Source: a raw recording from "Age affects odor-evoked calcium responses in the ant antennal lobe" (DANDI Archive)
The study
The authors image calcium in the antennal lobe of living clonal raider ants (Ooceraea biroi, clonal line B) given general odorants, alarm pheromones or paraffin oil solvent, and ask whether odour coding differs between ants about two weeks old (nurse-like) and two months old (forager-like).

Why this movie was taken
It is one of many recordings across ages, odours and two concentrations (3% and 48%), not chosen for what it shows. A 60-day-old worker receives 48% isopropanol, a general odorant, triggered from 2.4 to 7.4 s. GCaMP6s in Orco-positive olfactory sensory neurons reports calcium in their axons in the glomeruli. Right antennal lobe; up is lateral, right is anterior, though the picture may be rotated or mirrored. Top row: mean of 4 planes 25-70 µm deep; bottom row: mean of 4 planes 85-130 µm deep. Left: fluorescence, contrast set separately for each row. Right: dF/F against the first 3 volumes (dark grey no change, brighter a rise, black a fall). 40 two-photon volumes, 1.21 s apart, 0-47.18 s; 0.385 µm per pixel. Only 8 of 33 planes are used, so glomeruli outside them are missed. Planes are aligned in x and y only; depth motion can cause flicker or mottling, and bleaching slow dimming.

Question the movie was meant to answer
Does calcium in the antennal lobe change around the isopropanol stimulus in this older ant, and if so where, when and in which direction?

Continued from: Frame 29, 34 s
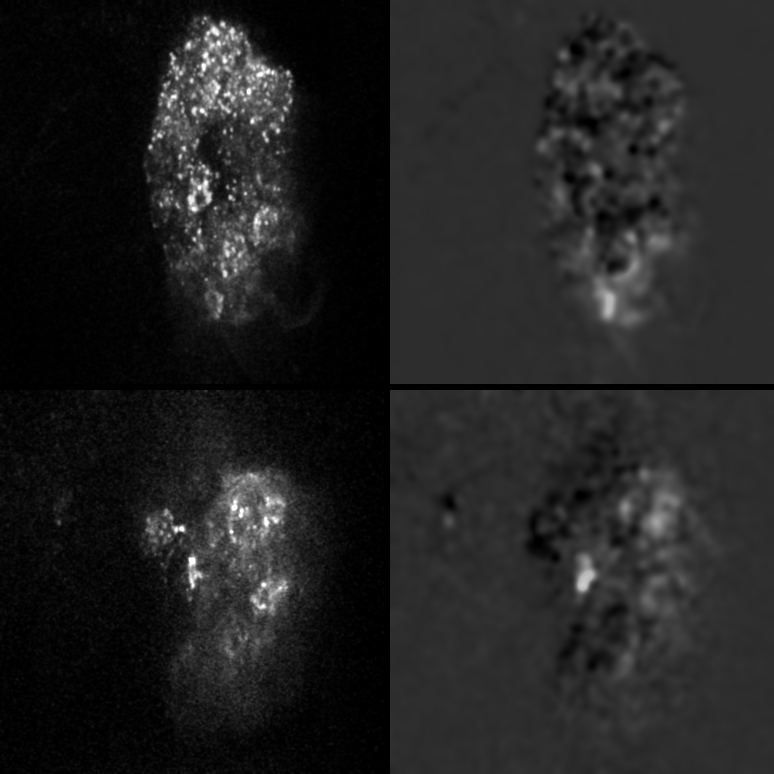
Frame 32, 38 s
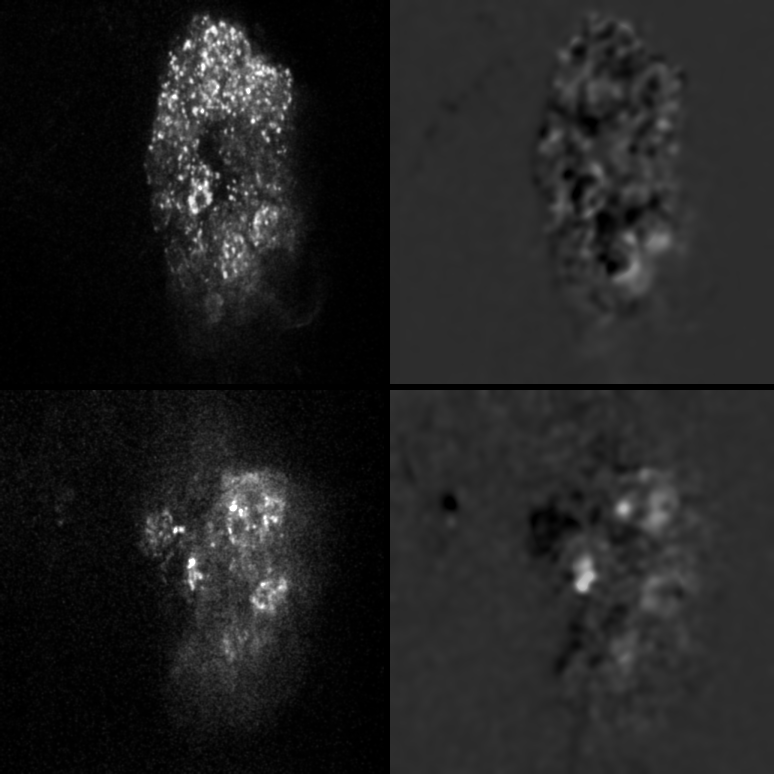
The sensory terminals at the medial tip lose their surge between 34 and 35 s and stay near baseline to 38 s, so this was another brief flicker, 27 s after nominal odour offset. The medial glomerulus beside them keeps its crescent and dark core throughout. My 34 s explanation was therefore too simple: if the jump that made the crescent had also supplied most of the tip's rise, both should have faded together. A spontaneous calcium burst at the tip is more plausible, and its glomerulus stays faintly visible as it dims. Still, near-complete loss in 1.2 s is fast for GCaMP6s, so a separate tilt of the tip or motion during part of a volume could contribute.

Deeper, the compact posterior glomerulus partly recovers by 36 s and darkens again at 38 s, probably from small depth shifts. The deep anterior rises and the dark spot outside the lobe persist, fitting lasting displacement. Nothing here is tied to isopropanol.

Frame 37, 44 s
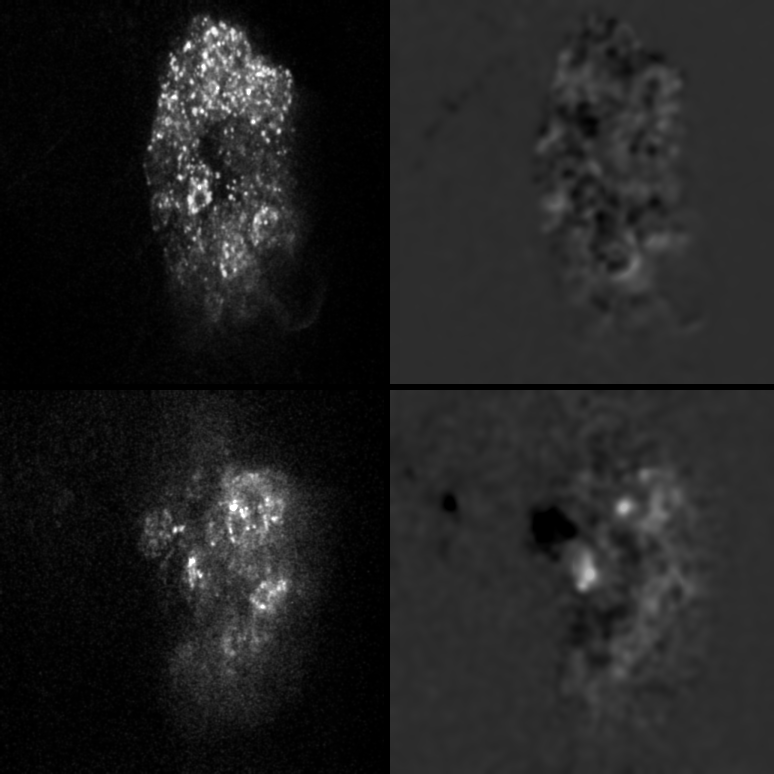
The sensory terminals at the medial tip flare once more at 42 s, about 35 s after nominal odour offset, and return to near baseline by 44 s. They had been quiet from 38 to 41 s. The neighbouring glomerulus's crescent weakens as the flare appears, so a depth shift may have contributed. But the crescent and mottling stay reduced at 44 s, when the tip is dark again, and the deep axons show no matching flare. Position alone therefore explains this flicker poorly, and a brief local calcium burst, probably spontaneous, gains support, although its loss within 1.2 s is still fast for GCaMP6s.

The deep compact posterior glomerulus falls at 39 s, partly recovers at 40 s, then darkens to its lowest level by 44 s. Its terminals remain visible but dimmer. Reversible depth shifts probably explain much of this; reduced resting calcium or bleaching could add to it. Neither change is timed to isopropanol, and recurrent tip flares keep the one at 4 s ambiguous.

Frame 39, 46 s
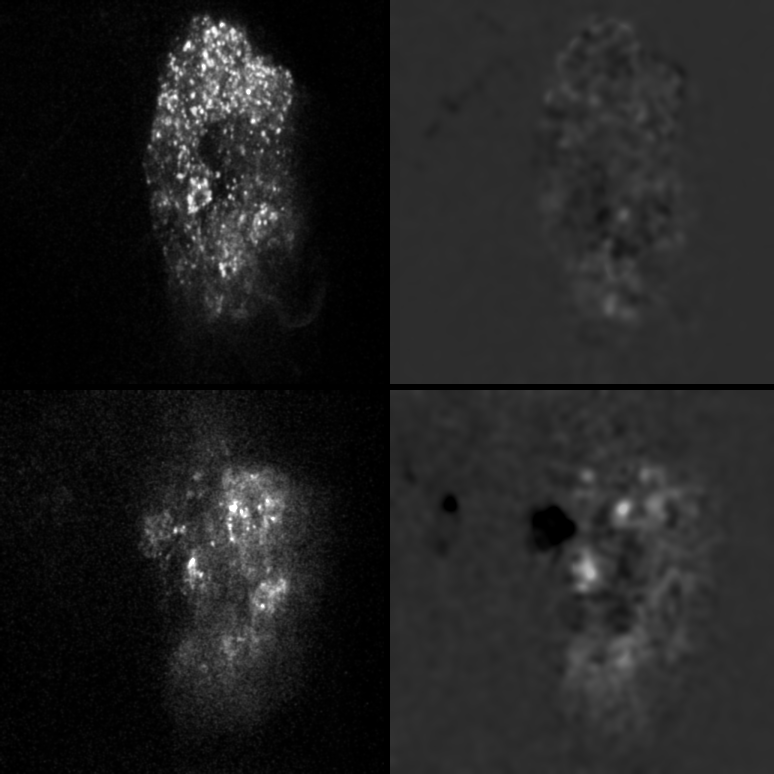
The medial end of the lobe brightens again almost 39 s after nominal odour offset, probably because the superficial brain moves back toward its starting depth, perhaps with some spontaneous calcium entry. Mottling and the medial glomerulus's crescent fade from 44 to 45 s and are nearly gone by 46 s. As they fade, the deeper axons at this end gain a broad, faint rise, and a compact rise appears at the superficial tip at 46 s, about a third as strong as at 4 s. The pairing recalls 4 s and, more faintly, 22 s, so brain position remains a possible part of the early tip signal. It is not a reliable link, however: the flares at 27 and 42 s came without a deep rise, and the tip was still quiet at 45 s after the mottling had gone.

The deep compact posterior glomerulus stays well below baseline while the superficial axons settle, as does the spot outside the lobe, and the neighbouring bright punctum stays raised. Deep tissue may remain displaced; bleaching or lower resting calcium could add to the dimming. The rounded lateral glomerulus, which rose during isopropanol, is now back near baseline, and none of the changes here belongs to the odour.

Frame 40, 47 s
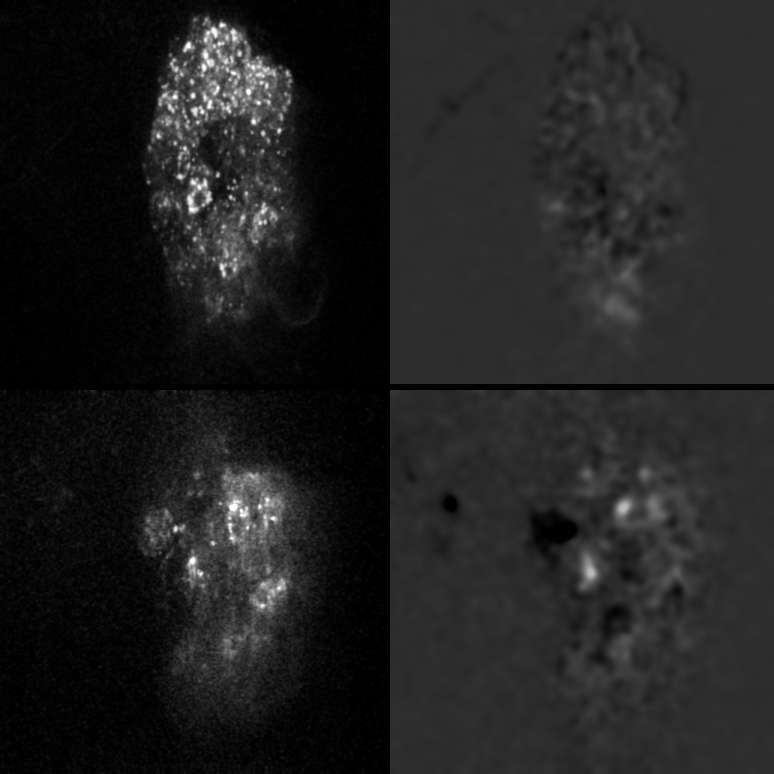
The medial end of the lobe is probably shifting position again as the recording ends, almost 40 s after nominal odour offset. The deeper axons there lose most of their broad rise within one volume and dark mottling replaces it, while the superficial tip's compact rise spreads into a smoother haze reaching toward the tip's edge. A similar, fainter sequence followed the rise at 22 s, and its return fits a recurring brain movement, though spontaneous firing may contribute to the tip.

The deep compact posterior glomerulus remains well below baseline, but its dark area changes shape while its terminals stay visible in raw fluorescence. Partial displacement explains that better than uniform inhibition of its axons.

In these planes, then, the rounded lateral glomerulus and the posterior superficial patches give the best evidence of an isopropanol response, a rise from 5 s; the lateral one has ended within about 2% of baseline after a slow, smooth fall. Movement in the same seconds keeps this probable rather than certain. The tip's rise at 4 s was timed to the odour but recurred repeatedly without it, and no fall is tied to the odour. Responses in unsampled glomeruli remain possible.

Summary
Orco-positive sensory axons carry odour signals from the antenna into the glomeruli, where spikes admit calcium that GCaMP6s reports and that drives transmitter release. At 0 s these axons showed no organised change. At 4 s terminals at the medial tip rose, but were back at baseline by 6 s. At 5 s a rounded lateral glomerulus and two posterior patches in the superficial lobe rose together, peaked at 6 s about 45 to 50% above baseline, and then faded. The posterior patches halved by about 12 s; the lateral glomerulus fell smoothly, halving by about 18 s and nearing baseline only at the end.

From 5 s the brain also shifted repeatedly in depth: mottling and a medial glomerulus's crescent appeared and vanished across many axons at once (16-21, 24-25, 34 and 44-46 s). The tip rose again at about 7, 22, 27, 29, 33-34, 42 and 46-47 s, without odour except at 7 s. Two deep anterior glomeruli climbed from about 10 s and stepped up with a jump at 16 s, and a deep posterior glomerulus was darkest from about 42 s. Displacement probably dominates these later changes, with spontaneous calcium entry possible at the tip.

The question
Probably yes: in these planes calcium rises in a few superficial glomeruli, in the rounded lateral one and along the posterior side, starting at 5 s, between one and two volumes after the trigger. A second isopropanol recording from this ant repeats the lateral and the more medial posterior rise, with the same onset and a slow fall; the middle patch does not clearly repeat. An alarm pheromone recording from this ant shows none of them. Two other isopropanol ants also show a rise at a similar posterior superficial site, though matching glomeruli between ants is uncertain. The lateral signal passes through later jumps almost unchanged.

The answer is not certain, because mottling starts in the same volume in both of this ant's isopropanol recordings but not with alarm pheromone, and labelled structures outside the lobe brighten at the same time. Those structures return to baseline by about 15 s and then fall below it, while the lateral glomerulus is still raised, so depth alone explains it poorly. The tip at 4 s fits the odour in time, but similar rises came long after it. Falls, such as the deep posterior glomerulus after 37 s, come too late and probably reflect displacement or dimming. Responses in unsampled glomeruli remain possible, and no solvent trial was compared.

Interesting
1. The medial tip's terminals flare repeatedly without odour, and the same end flickers in two other recordings from this ant. They could belong to spontaneously active sensory neurons, or to a mobile part of the lobe. My confidence in real firing is moderate: the flare at 42 s came and went while the neighbouring glomerulus looked much the same at 42 and 44 s, but some flares vanish within 1.2 s. Faster volumetric imaging with a calcium-insensitive reference fluorophore, before and after antennal nerve cut, would separate these.

2. Several superficial glomeruli look like rings, with bright axons around a dim core (0 and 34 s), including the lateral one whose ring brightens in place at 5 s. Sensory axons may terminate mainly in the rim, as in honeybees, leaving the core to other neurites. I am moderately confident in the ring, less in the explanation. Co-labelling sensory axons, projection neurons and synapses in fixed brains would test it.

3. The lateral glomerulus stays raised long after the odour, decaying with a time constant near 20 s, far slower than GCaMP6s itself, whose single-spike signals decay in about 0.7 s in mouse sensory neurons (PMC5898788). Its axons may keep firing, or concentrated isopropanol may linger at the antenna; slow drift in depth could add to it. I am moderately confident in the slow decay because it repeats. Recording antennal spikes while measuring odour concentration at the antenna, with solvent trials in the same ant, would tell these apart.

